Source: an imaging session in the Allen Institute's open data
# A mouse that brakes for change, and a visual cortex that dims when it stops

By the usual score, this mouse was poor at its job. It had to lick when a picture changed, and it did so in time on 42% of changes. Its legs tell a different story. It ran hard for most of the hour, almost never began licking at speed, and braked to a halt on two thirds of the changes it officially missed.

That habit exposes a division of labour in its primary visual cortex. Neurons about a quarter of a millimetre down, probably in the layer that receives input from the thalamus, answered a picture almost as well whether it was new or repeated, but nearly stopped answering when the mouse halted to drink. Neurons near the surface responded about twice as strongly to a new picture and kept about a third of their response during the halt. These are observations from one session in one mouse, and the mechanisms offered for them are interpretations.

## The circuit and the experiment

In the textbook circuit of primary visual cortex (V1), signals from the eye pass through the thalamus to layer 4. Layer 4 drives layers 2 and 3 above it, and these drive layer 5 below, which sends output to the rest of the brain. Responses along this route are known to weaken when a stimulus repeats and to strengthen when a mouse runs.

This six-month-old female carried a calcium indicator, jGCaMP8s, confined to cell bodies and expressed in excitatory and inhibitory neurons alike. A two-photon microscope followed 3,461 neurons about 9.5 times a second, in eight planes 400 µm wide, stacked from 38 to 311 µm deep. Activity is given as the percentage change in a cell's fluorescence.

The top plane held scattered cells, as layer 1 does. Cell bodies were densely packed and about 10.4 µm across from 77 to 235 µm, then grew to 12.5 µm at 311 µm. From this and from the responses described below, I take the deepest plane to be upper layer 5 and 235 µm to be layer 4, which I call the middle layer. That is shallower than these layers usually lie, and no marker confirms it.

The mouse was still in training, head-fixed on a running disc. One of eight natural pictures flashed for a quarter of a second every three quarters of a second, with grey in between. After an unpredictable number of repeats the picture changed, and a lick within 0.75 s earned water. Licking before the change restarted the wait, which happened on half of all trials. Five minutes of grey screen came before and after the task, and a short looped film ended the session. No pupil or eye measurements were available.

## 1. Most misses were changes the mouse reacted to

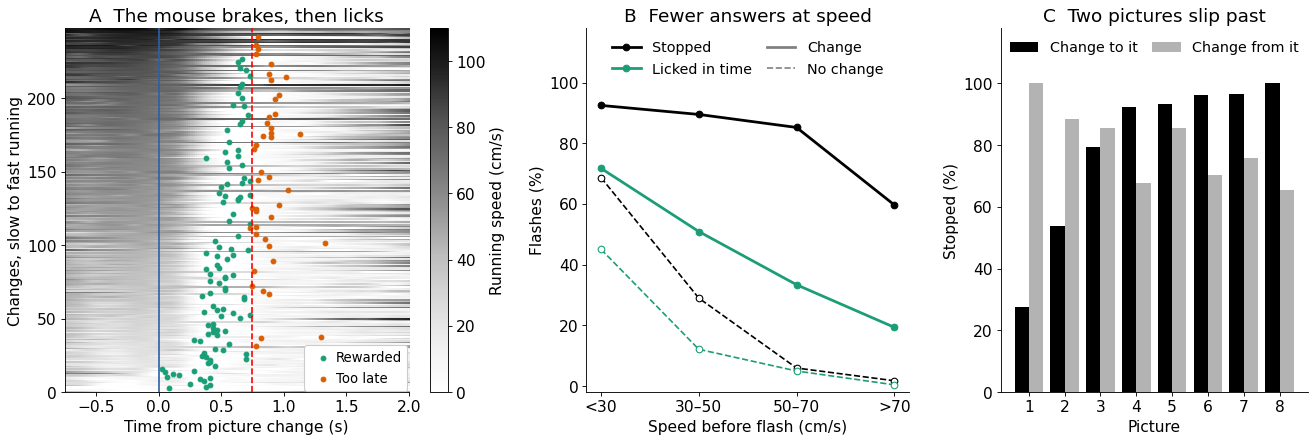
The mouse ran for 89% of the task, and its median speed was 47 cm/s. Yet 96% of its licking bouts began below 10 cm/s. In practice it had to stop before it could answer (panel A; dots are first licks and the dashed line is the deadline).

Of 224 changes that arrived while it was running faster than 20 cm/s, 80% brought it to a halt within a second. Unchanged pictures met at the same speeds did so 16% of the time. Braking began about 0.15 s after the new picture appeared. Even among the 138 misses in this set, the mouse stopped on 93. On 41 of those it licked just too late, typically at 0.85 s. On the other 52 it stopped without licking.

Stopping took 0.28 s from speeds of 20–30 cm/s and 0.60 s from above 70 cm/s. The share of changes rewarded fell from 72% at the slowest speeds to 20% at the fastest, while the share that drew a stop fell from 91% to 60% (panel B). The slow mouse was often guessing, however. Below 30 cm/s, unchanged pictures also drew a lick 45% of the time and a stop 69% of the time, whereas above 70 cm/s they almost never drew either.

Braking distance can account for the late licks, about 30% of the misses. The stops without a lick typically took only 0.44 s, which left time to answer. Either way, the visual system had already delivered its message on most of the trials counted as failures.

## 2. V1 registered even the changes the mouse ran through

On 34 changes the mouse never so much as halved its speed. Of these, 28 were changes to just two of the pictures (panel C above). Picture 1 drew a stop on 8 of 29 arrivals and picture 2 on 14 of 26, against 93% for the other six. Changes away from picture 1 drew a stop all 29 times. The mouse could evidently tell that picture from the others, and the difficulty lay in the direction of the change.

The cortex was not blind on these trials. Within 0.16 s of a change, the pattern of activity identified the new picture on every trial. The same early activity distinguished a change from the preceding repeat with 95% accuracy on held-out trials, where chance is 50%. It signalled a change on 29 of the 34 trials the mouse ran through. Cells that preferred the new picture gave 1.5 times their response to a repeat, both when the mouse ran on and when it stopped without reward. On rewarded trials they gave 1.4 times.

There is a hint that signal strength matters. The population's change signal was weakest for the two neglected pictures. But those pictures excited 16% and 23% of neurons, while a picture that excited only 15% stopped the mouse 96% of the time. For the two difficult pictures, slower running was the clearest predictor of which arrivals drew a stop (p = 0.004). The V1 signal alone did not predict it (p = 0.17), although at a given speed a stronger signal favoured stopping on some measures (at best p = 0.02).

Lopsided detection is known in this task, and a model in which synapses weaken with use partly reproduces it (Hu and colleagues, 2021). My guess is that a weakly driving picture leaves the signal near a threshold set outside V1, and that fast running raises that threshold.

## 3. The preference for change grows with distance from the middle layer

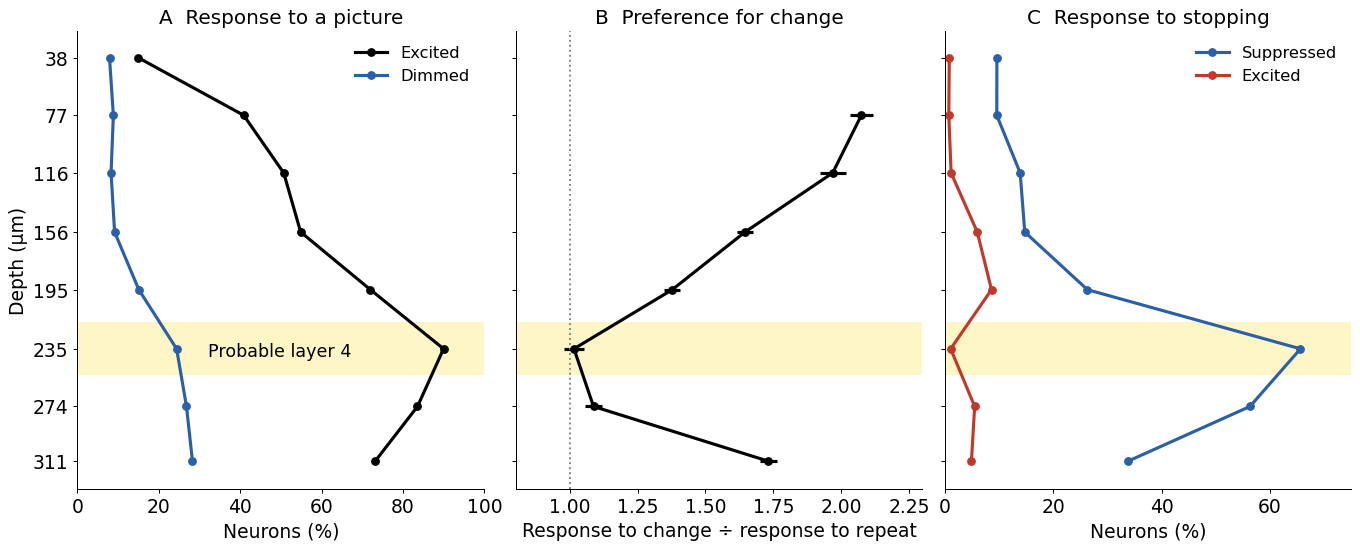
Overall, 64% of neurons were reliably excited by at least one repeated picture. The fraction climbed from 15% at 38 µm and 41% at 77 µm to 90% at 235 µm, then fell to 73% at 311 µm (panel A). A typical responsive cell answered one picture at 77 µm and three at 235 µm. A similar rise in responsiveness toward layer 4 is known for gratings (O'Herron and colleagues, 2020).

Sensitivity to change ran the opposite way (panel B). At 77 µm, cells responded 2.1 times as strongly to their preferred picture when it had just replaced another as when it had been repeating. The ratio fell to 1.4 at 195 µm, 1.0 at 235 µm and 1.1 at 274 µm, then rose again to 1.7 at 311 µm. The exact values depend on how lingering calcium is treated and which cells are counted. Other reasonable measures gave about 1.5 to 3.1 at 77 µm and 1.2 to 1.4 at 235 µm. The minimum always fell at 235 µm or in the plane just beneath it. The gradient held among cells with responses of similar size, and among cells that answered only one picture.

Braking did not create this gradient, because it was also present when the mouse ran straight on. Those trials show how quickly the advantage is spent: by the second flash, the average response was already close to its steady level.

The middle layer thus seems to report mainly what is on the screen, while the layers above and below add whether it was there a moment ago. If the adaptation were simply inherited from the eye or thalamus, it should be prominent in the input layer. More probably, most of it arises within the cortex, through synapses that weaken with use or through inhibition recruited by the previous flash. This recording cannot separate those two.

## 4. Stops turn visual responses down, most of all in the middle layer

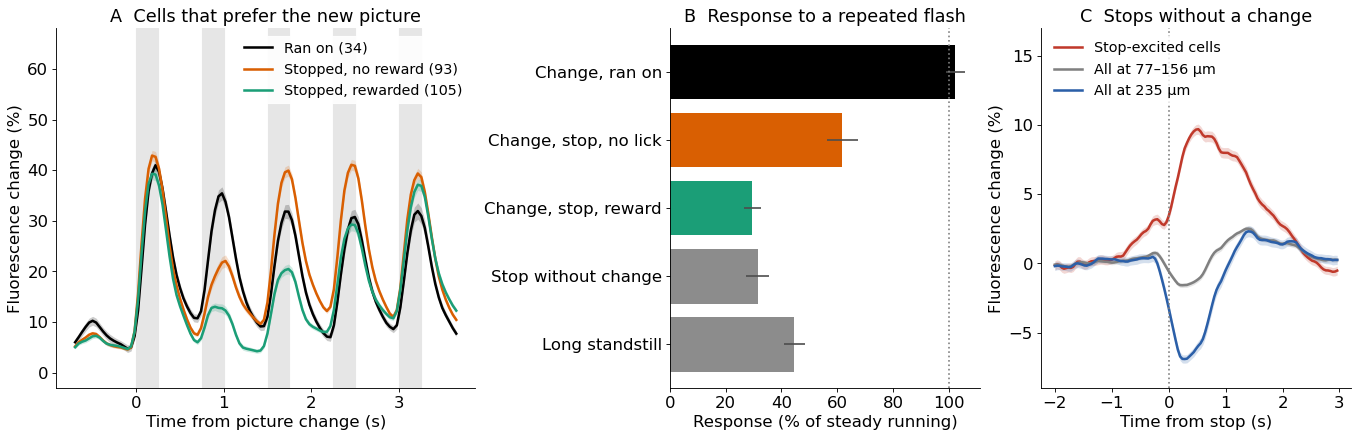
The second flash of a new picture usually arrived just after the mouse had halted. Cells that preferred the picture then responded weakly (panel A; grey bands mark flashes). On rewarded trials their response was 30% of what a repeated flash evoked during steady running. It was 36% at 77–156 µm and only 10% at 235 µm.

This could be mistaken for adaptation to the strong first flash, but when the mouse ran on, the second response was 102% of normal (panel B). Neither water nor licking was required. A stop without a lick left 62%. A stop with no picture change, usually accompanied by a fruitless lick, left 31% for a flash arriving at the halt.

Recovery roughly followed the legs. After a reward, successive flashes evoked 30%, 65%, 86% and 106% as the mouse drank and gathered speed. After an unrewarded stop it set off sooner, and the third flash overshot to 120%. The cells kept much of their selectivity throughout, and their activity still identified the picture on 85% of the weakest, post-reward flashes.

Across 378 stops, 30% of all neurons were reliably suppressed. They made up 66% of cells at 235 µm and 56% at 274 µm, against 10–15% at 77–156 µm (panel C of the depth figure). Much of that contrast arises because middle-layer cells were more than twice as active and had more to lose: among equally active upper cells, 44% were suppressed. The 235 µm population dipped on 96% of stops. When no change was involved, the dip was deepest about a quarter of a second after the halt and lasted roughly 0.7 s (panel C here).

Brain movement is a serious rival explanation. The tissue did shift at stops, and larger shifts went with deeper dips (correlation 0.43), so movement may swell the count of suppressed cells. But the cells' overall brightness fell by only 2–8%, far too little for loss of focus to remove 70% of a visual response. Responses were also down to 45% during long standstills, mostly spent licking, when the tissue sat in its usual place.

Running is known to amplify visual responses in the thalamus as well as in V1 (Aydın and colleagues, 2018). A sudden loss of that amplification might be felt most in the input layer, which would fit the depth profile. Speed is not the whole cause, however. At speeds of 10–30 cm/s, the third flash evoked 73% of normal when the mouse was drinking but 125% when it was setting off unrewarded. At eight gentler stops on the grey screen, the middle layer dipped less than half as much and the upper layers did not dip at all. Reaching for the spout may bring its own suppression, or a squint that reduces the light entering the eye. Without eye measurements that possibility stays open.

## 5. A minority of cells turns on as others turn down

Stops excited 135 neurons, about 4% of the total, raising their fluorescence by an average of 8% (red in panel C above). They were unevenly placed. Seventy-eight lay at 156–195 µm, where they made up 6–9% of cells, and another 40 lay in the two deepest planes. At 235 µm, between these two groups, only 1% of cells behaved this way.

These cells responded just as strongly to stops without licking, so they are not reporting water or the tongue. They also responded to seven of the eight stops on the grey screen, where there was no picture and little tissue movement. The tissue immediately around them dimmed while they brightened.

In the group at 156–195 µm, estimated firing was about four times higher at a standstill than above 70 cm/s, and was just as high at 15–30 cm/s as at rest. Their small response to each flash barely changed with speed. Slowness seems to add activity to these cells, whereas in the middle layer it scales the visual response down.

They began to brighten while the mouse was still slowing, about half a second before the middle layer dipped, and stayed bright after it had recovered. The collapse of the middle layer therefore cannot be their only trigger. My guess is that they receive their own signal about movement, perhaps inhibition that grows with running speed. Whatever its source, neighbouring cells can carry opposite messages about the same halt.

## 6. About two dozen cells announce almost any change

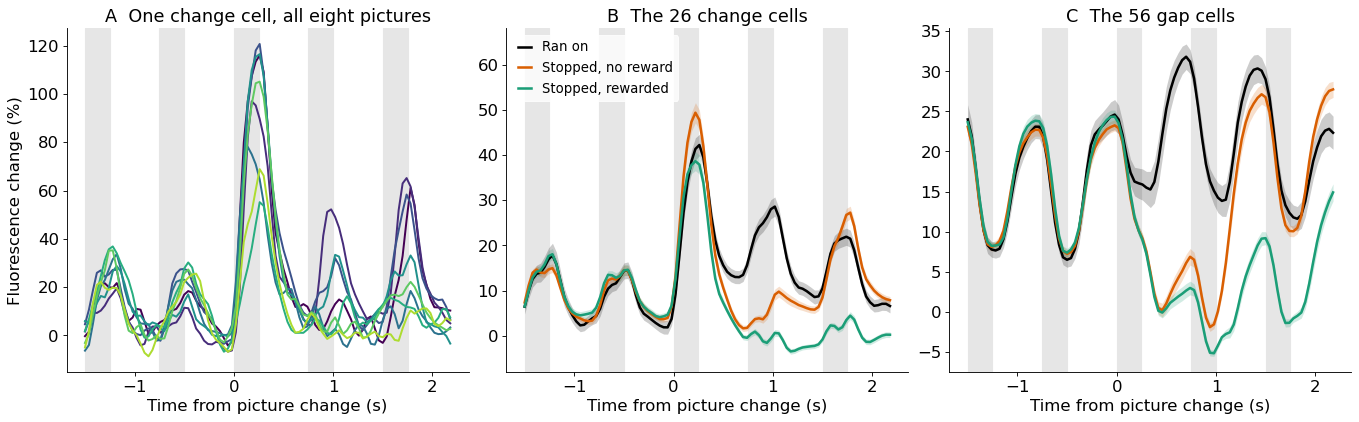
Most neurons that responded more to a change did so for only one or two pictures. Twenty-six cells, fewer than 1%, did so for at least six of the eight. They are the far end of a continuum, and a stricter or looser standard roughly halves or doubles their number. No cell qualified on the flash before the change. Eight lay at 77–156 µm and twelve in the two deepest planes, with only two at 235 µm.

One of the clearest, at 77 µm, rose by 83% for a change and by 15% for the preceding repeat, and favoured the change for all eight pictures (panel A). As a group, the cells rose by 36% for a change and 9% for the preceding repeat.

They reported the screen rather than the decision. They rose by 35% when the mouse ran on, by 32% when it earned a reward, and by somewhat more when it stopped unrewarded (panel B). On unchanged flashes that were followed by a stop, they gave only their ordinary 10%. On the single occasion when the film broke five minutes of grey, they rose by 55%, against 12% for other neurons. At the start of later loops they rose by no more than 8%.

A cell could behave this way by pooling many picture-selective inputs, each of which tires separately. Any new picture would then arrive through fresh synapses. Inhibitory interneurons are known to pool their neighbours broadly and are natural candidates, but the identity of these cells is unknown.

## 7. Some suppressed cells live in the gaps between pictures

About 16% of neurons dimmed during at least one picture, a fraction that rose from under 10% in the upper planes to 28% in the deepest. Fifty-six dimmed for five or more pictures and oscillated in opposition to the screen (panel C above). Their average fluorescence fell to 8% above baseline by the end of each flash, then climbed through the grey interval to 24% just before the next.

Most seemed to do more than recover from inhibition. In 70–90% of them, depending on how the baseline is set, the peak between flashes exceeded the cell's level during running on a prolonged grey screen. The flashing sequence may drive them, or they may rebound after each picture. Their rhythm also depended on movement. Stops suppressed 46 of them, and in the gap after a rewarded change their fluorescence reached only 2%. The contrast with running on is exaggerated in the figure, because a change to picture 1, which the mouse often ran through, left these cells unusually active.

Inhibitory neurons that express the peptide VIP are known to ramp up between familiar pictures in this task and to fall at picture onset (Garrett and colleagues, 2020). They are also known to favour running. The shallower gap cells may well be VIP cells. However, 24 of the 56 lay in the two deepest planes, and some could simply be responding to the picture's disappearance. No flashes were omitted at this stage of training, so anticipation cannot be told apart from a delayed response to the previous picture.

## What the session adds

In this mouse the cortex went through a regular sequence at most changes. The new picture was identifiable within about 0.15 s, with its newness marked most strongly above and below the probable input layer. The mouse braked. That layer then fell quiet, the gap cells lost their rhythm, and a small set of stop-excited cells stayed active until the mouse regained speed.

Comparing rewarded with unrewarded trials would have hidden much of this. The first cortical response was nearly the same on both, and most unrewarded changes drew a clear reaction. The large differences came afterwards and tracked what the body did next.

